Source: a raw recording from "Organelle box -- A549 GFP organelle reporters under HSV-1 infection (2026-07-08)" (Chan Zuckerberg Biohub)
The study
Live A549 human lung adenocarcinoma cells, each well carrying one GFP-tagged organelle marker, are imaged uninfected or infected with mCherry-tagged herpes simplex virus 1 (HSV-1) at MOI 3 on a spinning-disk confocal.

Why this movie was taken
It is one of 32 infected fields (wells B1, C1) filmed with this marker, alongside 18 uninfected control fields (wells A1, D1); this one is from well C1. It was not chosen for what it shows, and fields of one well may overlap. Top left: GFP-SEC61B, an endoplasmic reticulum marker, as a maximum projection that may not span the cells' whole depth. Top right: label-free phase reconstructed from brightfield, one plane. Bottom left: the virus's mCherry, which fills infected cells, one plane. Bottom right: Hoechst (DNA), one plane. Seven frames, at 0, 3, 6, 9, 12, 15 and 18 h after virus was added; 0.351 µm per pixel. Fluorescence is reduced in size and shown at gamma 0.7 with fixed contrast; the brightest parts can saturate. Bleaching, drift and focus are uncorrected, and cells can move, divide or detach unseen between frames.

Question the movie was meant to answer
Over 18 h with HSV-1, what happens, if anything, to the ER marker, cell shape, viral mCherry and nuclear DNA stain, and when?

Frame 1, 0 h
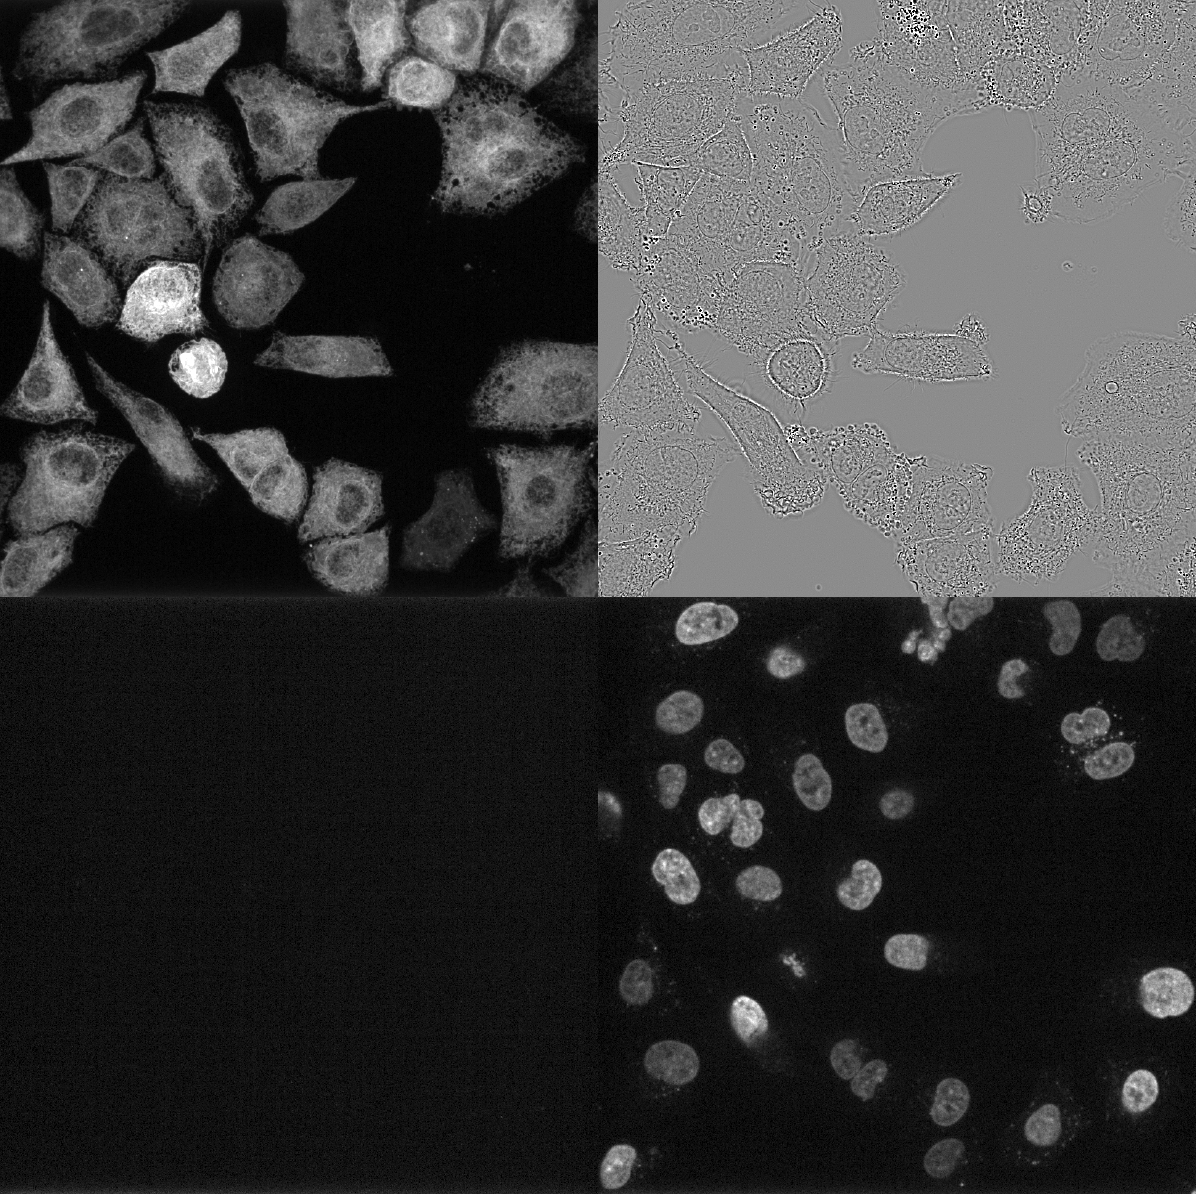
These A549 cells are still running normal epithelial physiology, before the virus has produced any detectable product. Each cell's ER is marked by GFP-SEC61B, a subunit of the SEC61 channel through which new secretory and membrane proteins enter the ER. The marker outlines the nuclear envelope, which is continuous with the ER, packs the perinuclear cytoplasm and thins toward the cell edges into a looser mesh with dark vacuole-like gaps. Its level varies several-fold between neighbours, so each cell is best compared with itself later.

The cells are mostly flat and spread, in loose groups beside open substrate. Most nuclei have smooth outlines and textured chromatin, though a few are lobed or clustered. One rounded cell, tethered by fine spikes, holds a small irregular clump of DNA; it is probably in mitosis, though early death would also round a cell.

In other work, HSV-1 delivers its genome to the nucleus, builds replication compartments that displace host chromatin, and uses host ribosomes and the ER to make envelope glycoproteins. The experiment tests whether that takeover reshapes the ER, nucleus and cell. Viral mCherry is at background everywhere, as expected before viral gene expression, so this frame is each cell's own baseline.

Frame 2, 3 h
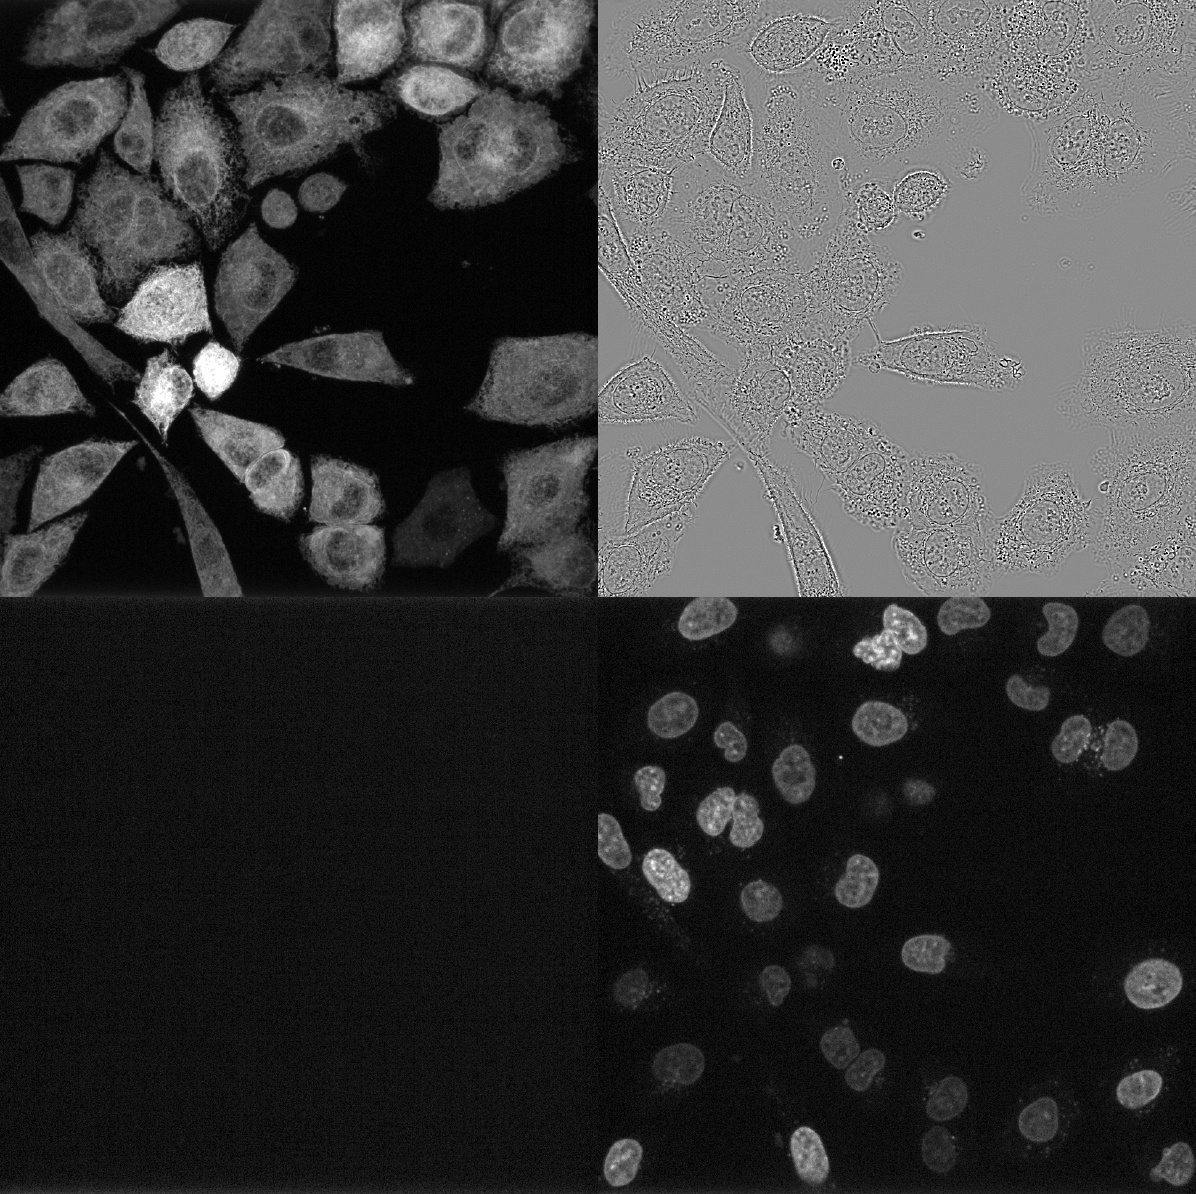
The cells are still dividing, migrating and keeping their ER intact, with no detectable viral takeover by 3 h. The rounded cell with the DNA clump has been replaced by two adjacent small cells that share its unusually high GFP-SEC61B level, each with its own nucleus. This supports the mitosis reading over early death, and daughters inheriting the parent's ER would explain the matched brightness. A second pair of small, rounded cells lies where a dim spindle-shaped cell had been, probably another division, though it was not caught in the act.

Elongated cells have shifted markedly through the open space, so motility persists. In most cells the ER still forms a nuclear envelope rim and peripheral mesh; dark gaps are fewer in some spread cells, possibly from vacuole turnover or altered cell thickness. Interphase chromatin remains textured.

Viral mCherry is still at background. Entry or early gene expression could be under way, since the reporter must be made, folded and matured before it is visible.

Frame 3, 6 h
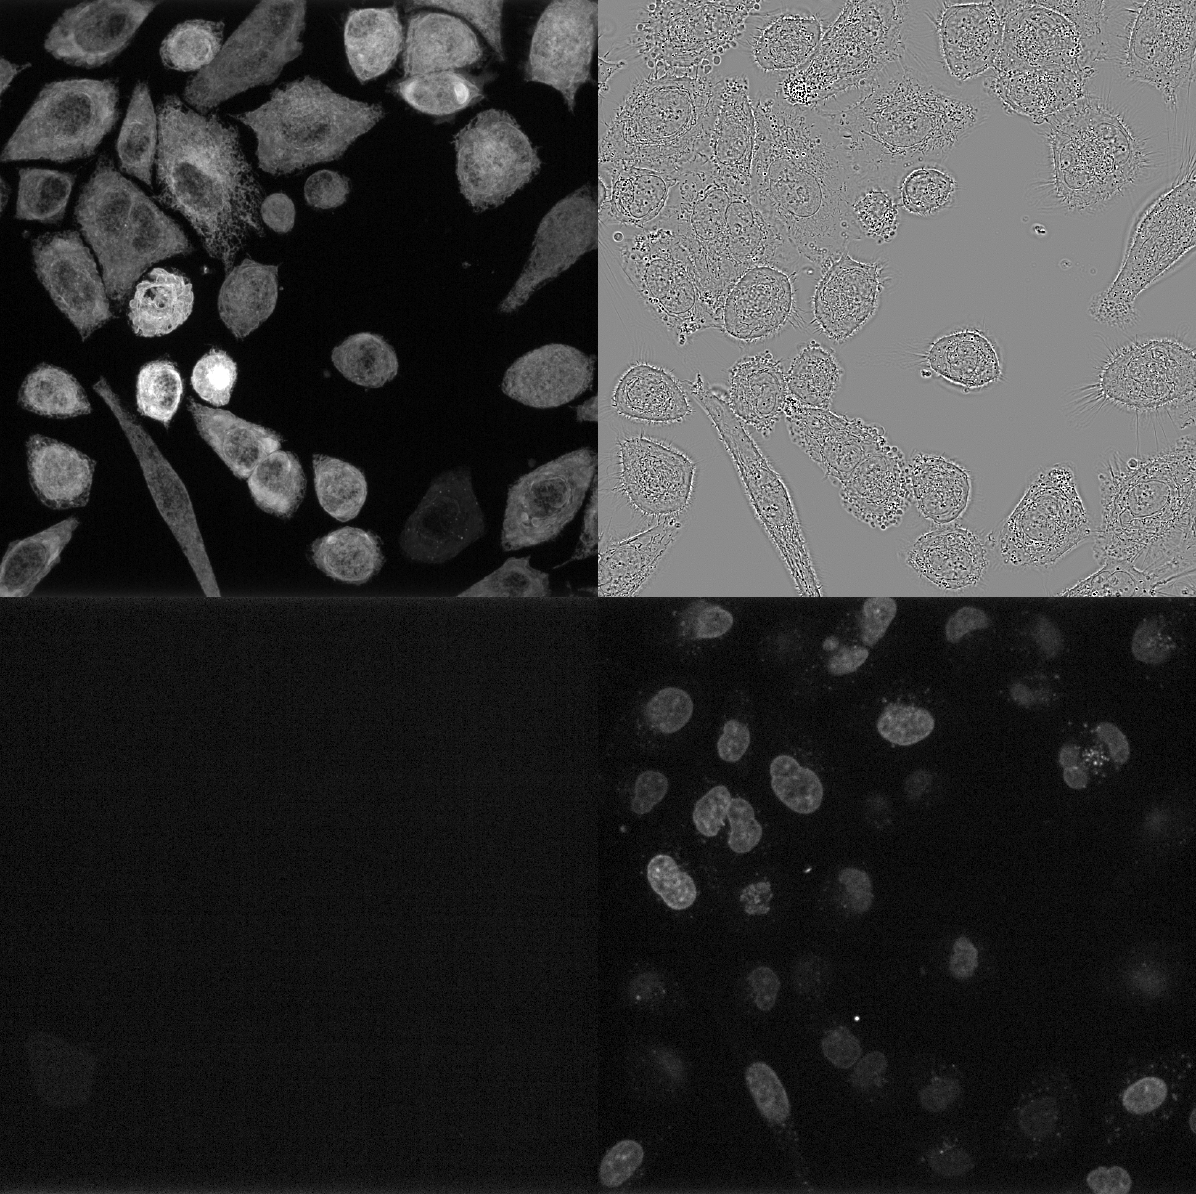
The cells are now losing their spread adhesion and contracting, probably an early cytopathic effect of HSV-1. Several flat or pointed cells have become compact ovals, leaving fine spikes that look like retraction fibres, and two abutting neighbours have separated; the population's footprint has dropped from about 60% of the field at 3 h to about 49%. Others remain elongated or flat, so the response is uneven. In three uninfected fields the cells keep spreading to cover more substrate over the same hours, so the contraction goes with the infected wells, though it could follow from virus entry, early viral products or something else in the inoculum.

Viral mCherry has just risen above background in one cell, which has contracted from a pointed shape. All other contracted cells lack detectable mCherry, so the shape change precedes a visible reporter. In fibroblasts infected with a reporter HSV-1, rounding usually began once a late viral glycoprotein was visible (PMC7948757), so this contraction looks early.

The ER follows the contraction, packing around the nucleus, while a spread cell keeps a lacy peripheral network. One strongly expressing cell has rounded up with folded ER around dark gaps, and its DNA is a clumped mass without a smooth nuclear outline; it is probably entering mitosis, so division has not yet stopped. Many nuclei look dimmer and blurred in Hoechst, more than in uninfected fields. Rounding lifts some out of the single focal plane, but a few flat, sharply outlined nuclei dim too, so the cause is open and DNA loss cannot be inferred.

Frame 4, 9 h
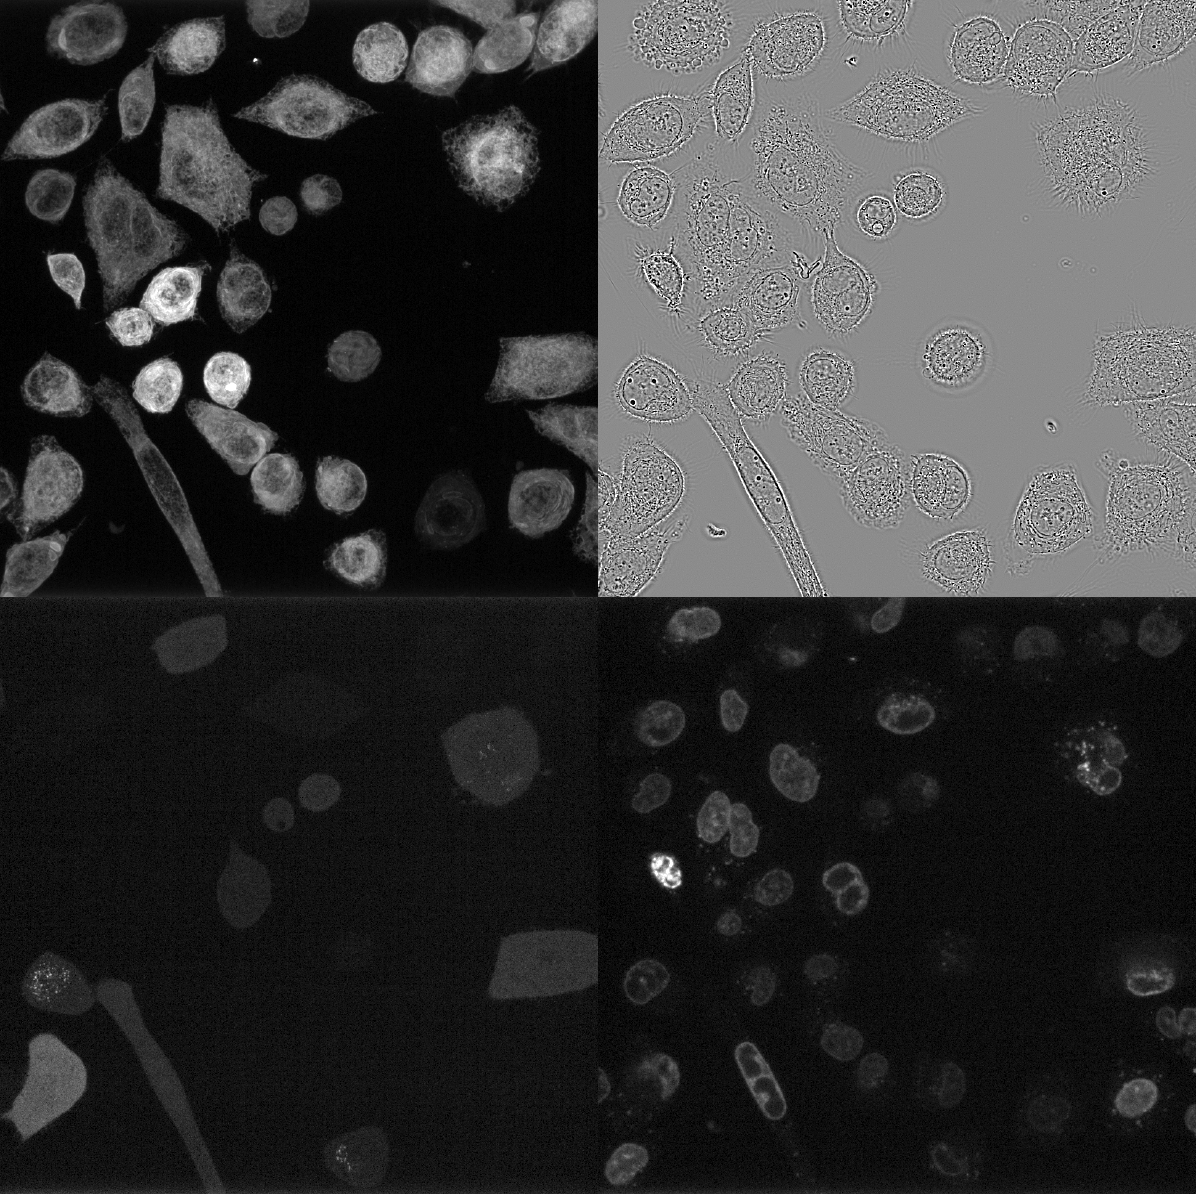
HSV-1 has now visibly taken over a substantial fraction of the cells. Viral mCherry is clear in roughly ten cells, with a few more barely above background, and the one that was positive at 6 h is now brightest. A few also hold mCherry puncta, whose identity is unclear.

Nuclei are being reorganised too: the mCherry-positive spindle cell's Hoechst is pushed to the nuclear rim and a few internal bars around dark spaces, and the teardrop cell looks similar. This fits expanding replication compartments displacing host chromatin, which in other work occur together (PMC6832731); uninfected nuclei keep textured interiors. Both cells keep a continuous ER, while a large positive cell has concentrated ER centrally with a coarser peripheral mesh.

The population has contracted further, to about 39% of the field. The spindle cell shows that takeover does not require rounding, and several compact cells remain mCherry-negative, so shape does not tell which cells express the reporter, even though uninfected fields show no such contraction. The cell that held clumped DNA at 6 h has been replaced by two similarly bright, nucleated cells of unequal size, so it probably divided.

One formerly spread cell has shrunk, with intensely condensed DNA and no detectable mCherry. It is probably dying, whether or not from infection.

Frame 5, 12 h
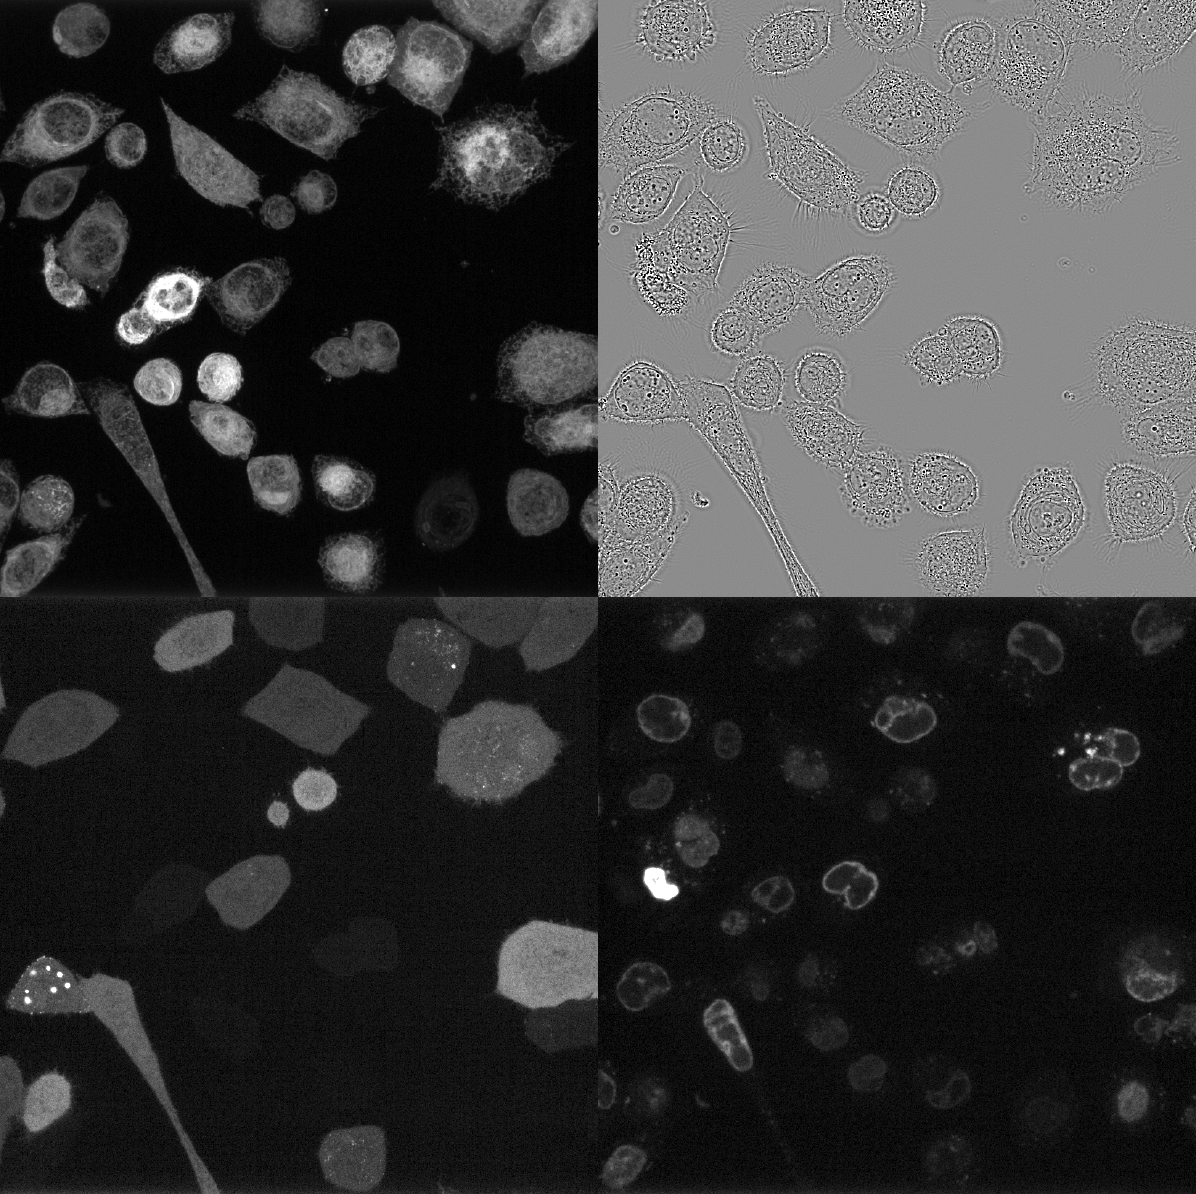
HSV-1 gene expression is accelerating and spreading through the population: mCherry-positive cells have roughly doubled to nearly twenty, while cells positive at 9 h, such as the teardrop cell and the small rounded pair, have brightened. The staggered onset probably reflects unequal viral dose or host state; in other work onset differs between cells by more than 3 h even at MOI 5 (PMC5671993). Second-round infection is possible but not shown.

Nuclear remodelling follows the same course. The left-hand spread cell, barely positive at 9 h, now has a thin Hoechst rim around a hollow, larger nucleus, and the teardrop cell's two lobes are clearer hollow outlines, supporting expansion of replication compartments.

The isolated round cell, faintly mCherry-positive and without a clear nucleus at 9 h, has become two abutting cells with similar weak mCherry and several small, uneven DNA bodies. It probably divided abnormally; in other work the HSV-1 protein ICP0 destabilises centromeres, and cells entering mitosis then split without segregating chromosomes (PMC3447814).

The ER persists but is reshaped: the large positive cell gathers it into coarse central masses with an open peripheral mesh, and the first cell to express mCherry now shows short bright ER flecks. One cell's fine mCherry puncta have become a few large bodies, perhaps aggregates or lysosomal deposits.

Contraction has levelled off overall: the spindle cell and a broad mCherry-negative cell retract, while the large cell respreads. The dying cell's DNA has collapsed into a denser mass, still without mCherry.

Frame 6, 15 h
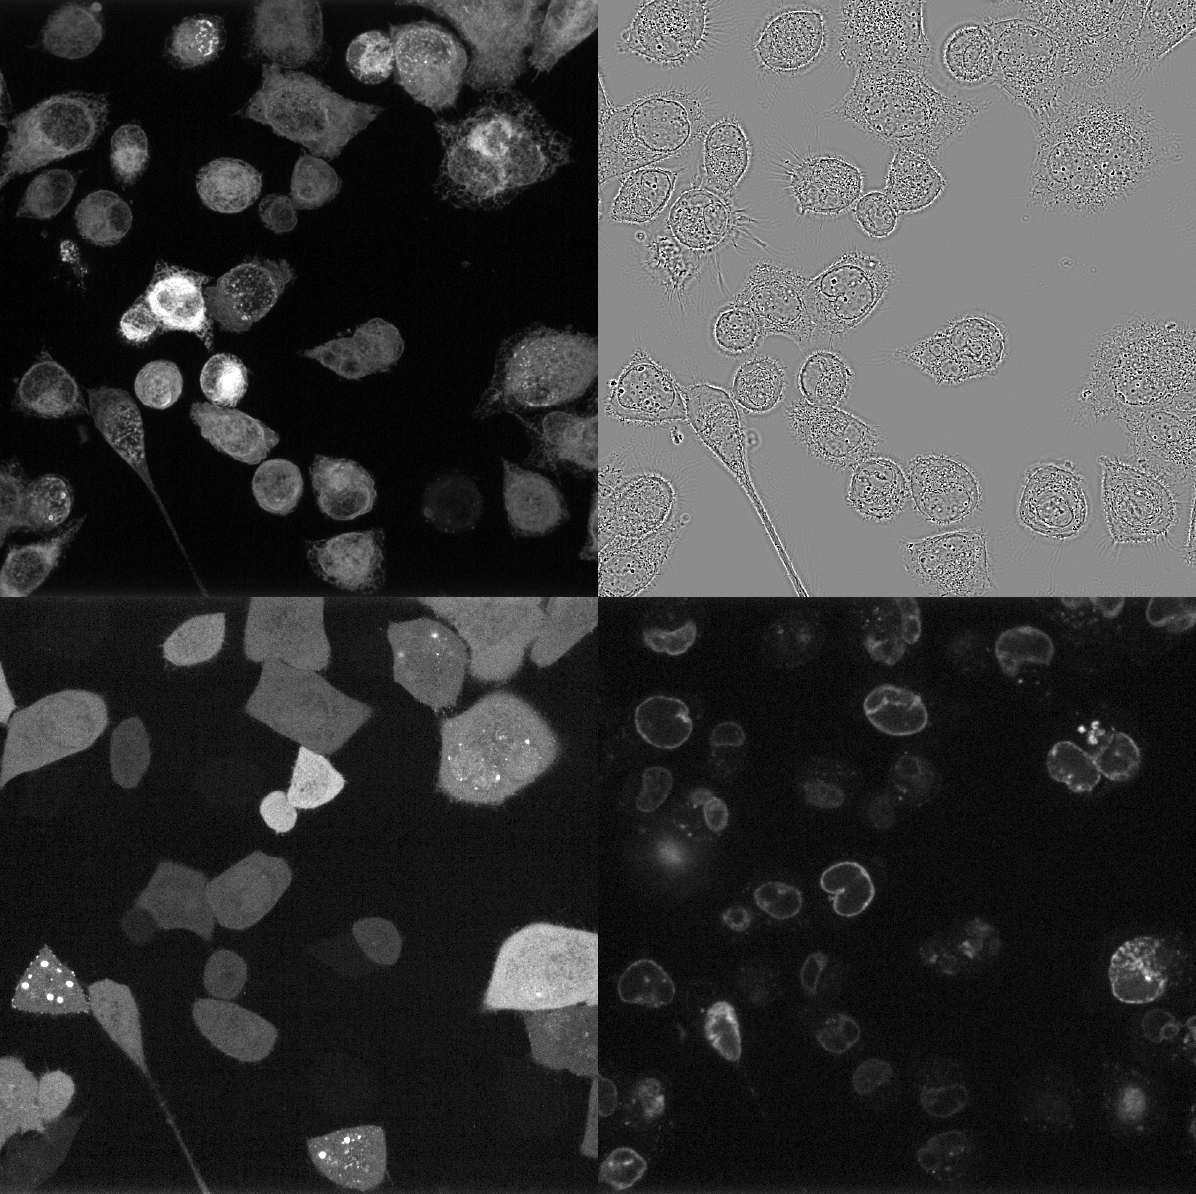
HSV-1 expression is now established in most of the population: just under thirty cells carry mCherry. The cells along the upper edge and the small pair have brightened strongly, and the brightest ER-expressing cell has become clearly positive. The two abutting cells that were equally dim at 12 h now differ several-fold with a sharp boundary, so their cytoplasms are separate.

Chromatin is being displaced further, and hollow nuclei are swelling: the left-hand spread cell's has grown by roughly 30% since 9 h, to about 320 µm². The fold between the two lobes of the teardrop cell's nucleus has partly opened, leaving a hollow, C-shaped Hoechst rim, consistent with replication compartments enlarging and probably merging. The spindle cell differs: as it retracts, its nucleus has shortened from about 29 to 23 µm and its DNA looks denser.

GFP-SEC61B has gathered into bright foci in several mCherry-positive cells, including that C-shaped-nucleus cell, where they lie over the nucleus, and a compact oval cell, while peripheral ER mesh persists in others. Uninfected interphase cells lack such foci. They may be ER stacking, nuclear-envelope remodelling, marker aggregation or uptake by lysosomes. The mCherry bodies are also coarser.

Contraction is not one-way: the larger of the small pair and the brightest ER cell have respread while infected, whereas an elongated cell barely above mCherry background has rounded up. The dying cell has become ER-marked fragments, and its DNA is a broad haze, probably out of focus rather than lost.

